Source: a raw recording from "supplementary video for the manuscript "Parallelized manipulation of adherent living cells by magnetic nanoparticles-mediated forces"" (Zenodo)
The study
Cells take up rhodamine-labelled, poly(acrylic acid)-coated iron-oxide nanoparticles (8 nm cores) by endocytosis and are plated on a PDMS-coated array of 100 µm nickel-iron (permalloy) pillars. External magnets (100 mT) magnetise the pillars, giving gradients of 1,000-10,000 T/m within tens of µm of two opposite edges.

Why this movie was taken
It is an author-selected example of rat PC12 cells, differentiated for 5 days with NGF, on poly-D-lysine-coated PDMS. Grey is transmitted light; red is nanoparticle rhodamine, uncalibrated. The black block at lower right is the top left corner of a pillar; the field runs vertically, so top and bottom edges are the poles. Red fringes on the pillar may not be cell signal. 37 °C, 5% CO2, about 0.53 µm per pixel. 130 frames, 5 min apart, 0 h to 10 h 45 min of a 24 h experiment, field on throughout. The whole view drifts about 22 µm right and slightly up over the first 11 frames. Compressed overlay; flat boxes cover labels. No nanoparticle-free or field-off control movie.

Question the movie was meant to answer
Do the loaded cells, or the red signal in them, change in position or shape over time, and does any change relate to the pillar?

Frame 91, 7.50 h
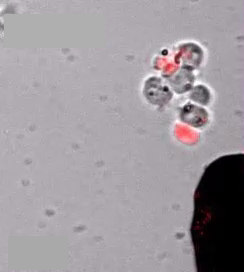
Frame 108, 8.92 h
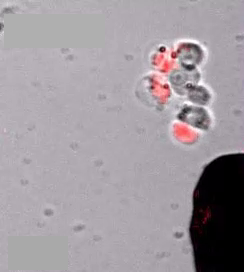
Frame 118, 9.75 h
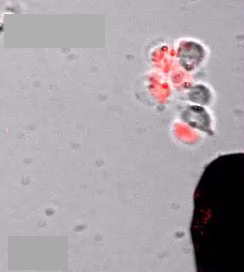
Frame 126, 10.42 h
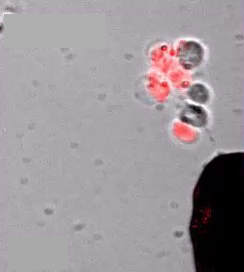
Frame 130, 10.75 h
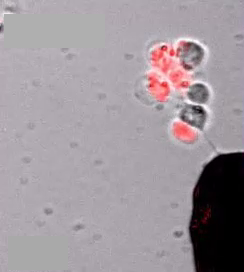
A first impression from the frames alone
A still-active cell sends a process to the pillar corner, then rounds up and leaves a lasting tether. Seen: after more than nine hours without sustained outgrowth, this cell extends a short process by 9.58-9.75 h. By 10.08 h a straight thread joins it to the pillar corner. The thread is partly lost from view at 10.42 h and spans most of the gap again at 10.75 h, when the cell's corner is pointed. The frame-by-frame notes put contact at 9.83 h. Known: filopodia can explore and leave retraction fibres, and beads pulled from cells draw membrane tethers. Inference: a fast protrusion followed by withdrawal fits best. A magnetically pulled vesicle or particle at the tip remains possible, although no label is detectable there. The notes report a similar thread in the companion field, which makes pillar-directed threads worth counting. One event toward the nearest large object cannot separate magnetic guidance from chance contact or topography.

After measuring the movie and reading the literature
Cell process reaches magnet corner, shrinks to thread
In one recorded event, a nerve-like cell loaded with magnetic particles sent a thick process to the corner of a nearby magnet and, within five minutes, became round again while staying joined by a thin, swaying thread, a kind of membrane tube the authors already describe for this video; whether magnetism caused it is untested.

The cause cannot be tested here: there is no field-off, particle-free or non-magnetic pillar movie, and the authors chose the fields. The claim below rests on one event in one of about eight cells.

The event itself is real. The second-lowest cell stays rounded for over nine hours; no comparable spike was found in frames 12-115. At 9.58-9.75 h it grows a blunt spike. At 9.83 h a thick, tapered process meets the pillar corner. One frame later the cell is round again and only a thin thread is left. Contrast along the cell-corner line rose from 5.8 +/- 1.1 grey levels to 42 and stayed at 11-24. A cusp on the pillar outline marks where the thread ends. Drift is negligible. Compression cannot create this sequence, although it may hide parts of the thread; at five-minute sampling, collapse and active retraction look alike.

The first reader's protrusion followed by withdrawal fits well. 'Lasting tether' needs narrowing: the thread sways, is only partly visible at frames 124-128, and carries a dark bead at changing positions. Its contrast falls below threshold in 2 of 12 frames. Tension and continuity are not shown.

The note that no label is seen at the tip is right, but it misses a small red patch on the pillar-facing side. The patch shifts about 1.8 um towards the corner and is lost from frame 117 on. An earlier dip ended at a compression refresh; later refreshes did not restore the patch. Entry of loaded endosomes into the process is possible. Fading below the display threshold is also possible, and no red was found in the process.

Against magnetic guidance: a much redder cell closer to the pillar makes no process; the patch sat there about nine hours first; the process collapses with the field on; S10 has a line lengthening away from a pole edge, and its processes point several ways. For it: the companion field has a thread from a red-capped cell to the pillar. The cell-to-pillar thread thus repeats in one of two other movies, the thick process in none.

The nearest paper is the source, PMC7555211, which reports thin, waving, loosely attached membrane tubes from unbranched PC12 cells towards pillars, citing Video S11 and Figure 4c, and attributes them to magnetic endosomes. Left as new are details from one event: a thick process first, its collapse within five minutes, and loss of the red patch.

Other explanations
1. Magnetic pull on loaded endosomes starts the process (the authors' explanation): about 0.35 as a contributor, compatible with the best explanation. For: pillar-facing red patch shifts towards the corner, then disappears as the process forms; the companion's thread leaves a red-capped cell. Against: no red at the tip; patch present for about 9 h before any process; 1 much redder neighbour, closer to the pillar, makes none; the process collapses with the field on; S10 line grows away from a pole; no control.
2. Spontaneous or NGF-driven protrusion meeting the nearest large object: about 0.6 as a sufficient cause. For: S10 processes point in several directions; one event. Against: in both S11 fields the long thread goes to the pillar (2 of 2 threads), but these are author-selected and the pillar is the nearest object.
3. Debris, focus, drift or codec making the event: under 0.03; codec can explain missing thread parts.
4. Process from a hidden cell on the pillar: about 0.05; visible growth starts at the rounded cell.

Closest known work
PMC7555211 (opened; source paper) is nearest: same video, same pillar-directed, waving, loosely attached tubes, explained by magnetic endosomes; also a cortical neuron whose thin process elongated at about 0.12 mm/h and then thickened. Left as new: here a thick process came first and thinned to a thread, with loss of a small red patch (1 event).
PMC5962660 (opened, passages only; review): low-pN magnetic forces orient neuronal growth; no such PC12 sequence in the passages read.
PMC9653228 (not opened; abstract start): labelled neurites steered by magnetic gradients.
PMC7018976 (not opened; abstract start): membrane nanotubes may be beaded.

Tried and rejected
Drift: background shifts below 0.5 px per frame. Codec as the whole cause of the red loss: later background refreshes did not restore the patch, though slow fading plus a display threshold remains possible. Other dim red objects as a fading control: the upper-right region chosen had none (0 throughout), so that control was uninformative; pillar fringe red did not fall. Thin tip at the corner already at frame 118: line contrast 11.7 exceeds baseline, but cusp 0.47 px is within baseline maximum 0.52, so not established. Red at the tip at frame 118: one peak of 16, like peaks of 10-20 elsewhere, rejected. Push by the bright neighbour: its centroid moves about 1 px, small. Earlier thread: one hit at frame 38, not followed up. Literature searches found nothing closer. No blind count of thread directions.

